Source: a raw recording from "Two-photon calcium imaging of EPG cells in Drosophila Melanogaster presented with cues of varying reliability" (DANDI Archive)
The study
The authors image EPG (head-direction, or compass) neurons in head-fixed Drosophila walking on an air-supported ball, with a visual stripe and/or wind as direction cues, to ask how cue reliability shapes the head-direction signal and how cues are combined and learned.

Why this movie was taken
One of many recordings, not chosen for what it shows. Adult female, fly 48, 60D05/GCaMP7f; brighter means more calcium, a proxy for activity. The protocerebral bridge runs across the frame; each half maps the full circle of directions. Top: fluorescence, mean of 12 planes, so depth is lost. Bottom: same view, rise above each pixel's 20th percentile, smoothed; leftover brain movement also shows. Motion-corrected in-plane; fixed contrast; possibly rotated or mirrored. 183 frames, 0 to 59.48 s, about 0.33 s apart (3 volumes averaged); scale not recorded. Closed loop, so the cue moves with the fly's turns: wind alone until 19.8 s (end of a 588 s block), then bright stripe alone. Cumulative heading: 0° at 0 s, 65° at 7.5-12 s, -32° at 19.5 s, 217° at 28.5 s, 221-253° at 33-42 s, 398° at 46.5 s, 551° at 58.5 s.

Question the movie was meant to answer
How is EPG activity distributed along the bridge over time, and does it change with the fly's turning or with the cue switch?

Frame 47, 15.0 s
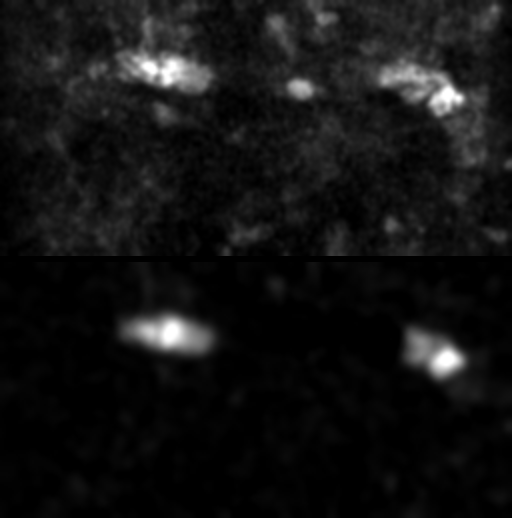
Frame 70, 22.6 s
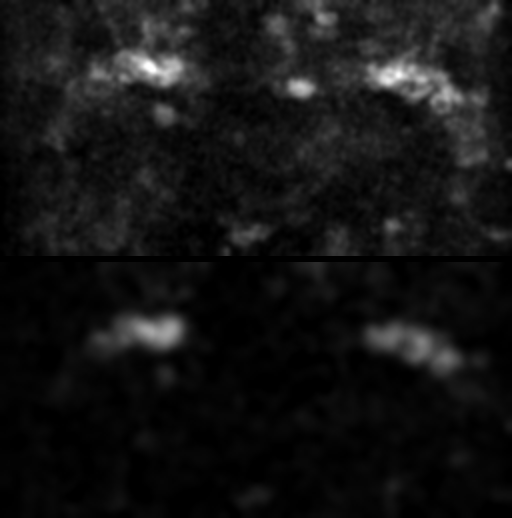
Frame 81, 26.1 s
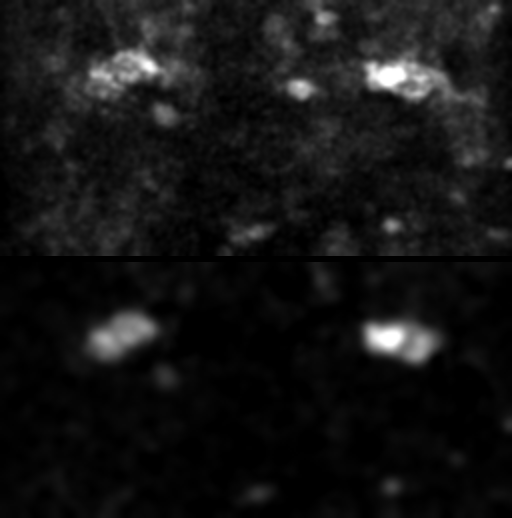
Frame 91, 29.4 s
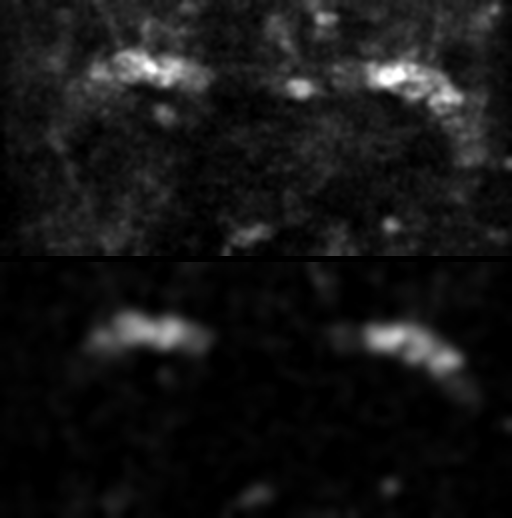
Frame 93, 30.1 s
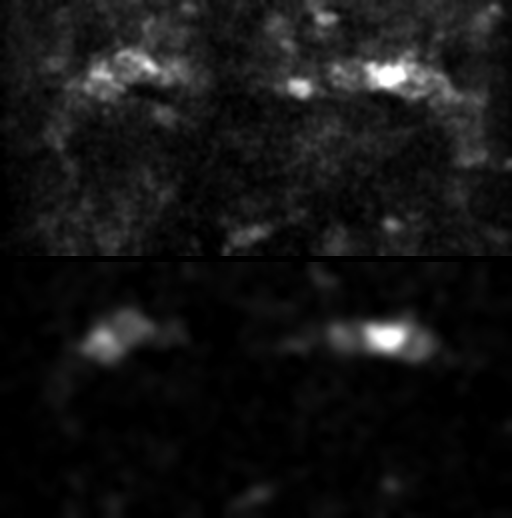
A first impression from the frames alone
A dim bump after the switch that local glomerular brightness does not explain. In the frames, both copies are dim and flat at 21.9-23.5 s, about 2-4 s after stripe onset. When the bump returns to nearly the same glomeruli at 49.0-51.0 s, both copies are clearly brighter, although the profile is again broad. Breadth therefore recurs with place but the dimness does not, so expression differences cannot account for it. My summary stressed dimming in one copy for about a second and probably understated this. Reduced certainty after losing wind, or an untrained visual map, would fit the study's question. Walking speed, which also scales EPG activity, is not given.

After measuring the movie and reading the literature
Dim compass signal not clearly tied to cue swap
In one fly, the compass signal had a low, spread peak two to four seconds after wind was replaced by a stripe, but signals as dim or dimmer occurred away from the switch, and none of three other flies with the same switch clearly showed it, so a switch effect is not supported and the cause is unknown.

First, what cannot be tested: this is one switch in one fly, forward speed was not supplied, and raw volumes were not available. The cause of the event therefore stays unproven.

The compass cells form two copies of an activity bump. At 21.9-23.5 s, soon after wind was replaced by a stripe, both are broad with low peaks (mean 205). Of seven other runs with nearly the same profile, six are brighter, by up to 1.54x in total and 1.69x in peak. The exception is the start of a non-turning period. Background and a reference spot did not dim. Static local brightness thus fails as the sole explanation, as the first reader said.

The step to a switch effect is not supported. The bright visits at 47-51 s come from a time when all three other places tested were also brighter, by about 1.1-1.35x. Against the seconds before the switch, total fell 12%, or 2% in the bottom panel; the peak fell more, so much of the visible change is spreading. Signal was far lower at 7.5-12.5 s under unchanged wind, and three periods 10-21 s after the switch had peaks at least as low. Peaks had recovered by 24.2 s under the same stripe.

In three other flies with the same switch, place-matched later totals were 0.75-0.97x, 0.83-1.01x and 0.94-1.27x, so none clearly repeats the pattern. One of two flies with the opposite switch does resemble it, at 1.10-1.48x; the other had a single later match.

My leading reading, at about 70%, is an ordinary amplitude fluctuation with spreading while the bump moves. The bump slides, returns and leaves again as heading swings, and a mixture of old and later profiles captures 94-97% of the energy. Three-volume averaging and slow calcium could contribute, but a stationary broad bump would fit too.

Several results go against this reading. Bump speed is only weakly related to concentration (-0.22). Brisk turning should raise amplitude (PMC9729112), and a published ellipsoid-body study found width unchanged with angular velocity (PMC5440168). Concentration relative to the prior 5 s was below all sham times. Position, turning and time leave an unexplained shortfall of 15% in total and 26% in peak, although 8-10% of other windows are lower.

The source paper relates bump shape to cue informativeness over blocks or 60 s windows; the passages read report no dip of this kind. What is left is one real, unexplained short dip of a familiar kind, not evidence of lost certainty. Interest is low.

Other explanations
1. Switch-related uncertainty or untrained stripe map, about 12%. For: timing, lower concentration, brighter later visits in this fly, some resemblance in fly 50. Against: peaks recover to 322/335 at 24.2 s under the same stripe; low windows also occur 10-21 s after the switch and before it; flies 59 and 60 go the other way; average single-cue profiles are similar in the paper.
2. Slow arousal, walking-speed or stripe-learning gain as a contributor, about 40% (overlaps the leading reading). For: three tested places brighten by 1.1-1.35x late; in all 4 clips with enough non-turning frames, total was lower then (0.65, 0.86, 0.69, 0.61 of turning). That is few bouts with overlapping frames. Cannot be separated: arousal, forward speed and learning all follow time.
3. Static glomerular brightness alone, <5%. The place is broad at several visits, so anatomy may contribute to breadth.
4. Focus, motion or bleaching, <5%. Steady background and reference; local z shift is not excluded, because 12 planes are averaged.

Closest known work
Nearest: PMC9729112 (opened): EPG bump amplitude is higher at higher rotational speed. Same: amplitude varies with behaviour, as in the lower signal while not turning. Differs: no cue swap, and it does not explain a low peak while turning.
PMC5440168 (opened): E-PG amplitude, not half-width, varies with angular velocity; the width result is against movement-driven broadening.
PMC12321575 (opened): more informative or combined cues give a narrower, taller bump over blocks; no seconds-scale test found.
PMC13450861 (seen in search, not opened): spiking model of fluctuation and uncertainty.
Left as new: only one unexplained short event in one fly; no new biological claim.

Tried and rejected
- Static brightness as sole cause: 6 of 7 matched runs brighter.
- Global focus or laser loss: background and reference steady.
- Position, turn and time model: weak fit, so it does not account for the dip; the residual is low but not unique.
- Sham times in six movies: overlapping and autocorrelated, so fractions are not p values.
- Place matching: added after my first draft; it shows a late clip-wide brightening and a resemblance in fly 50 that I had not reported.
- Mixture test cannot tell a transit from a static broad bump, and underpredicts late peaks (276-307 against 334-358).
- Averaging and processing: three volumes per frame can broaden a moving bump and lower its peak but should not much change the total; plane averaging hides depth. Clip-based baselines and my approximate arcs (fly 59's mid-bridge is nearly invisible) affect absolute values.

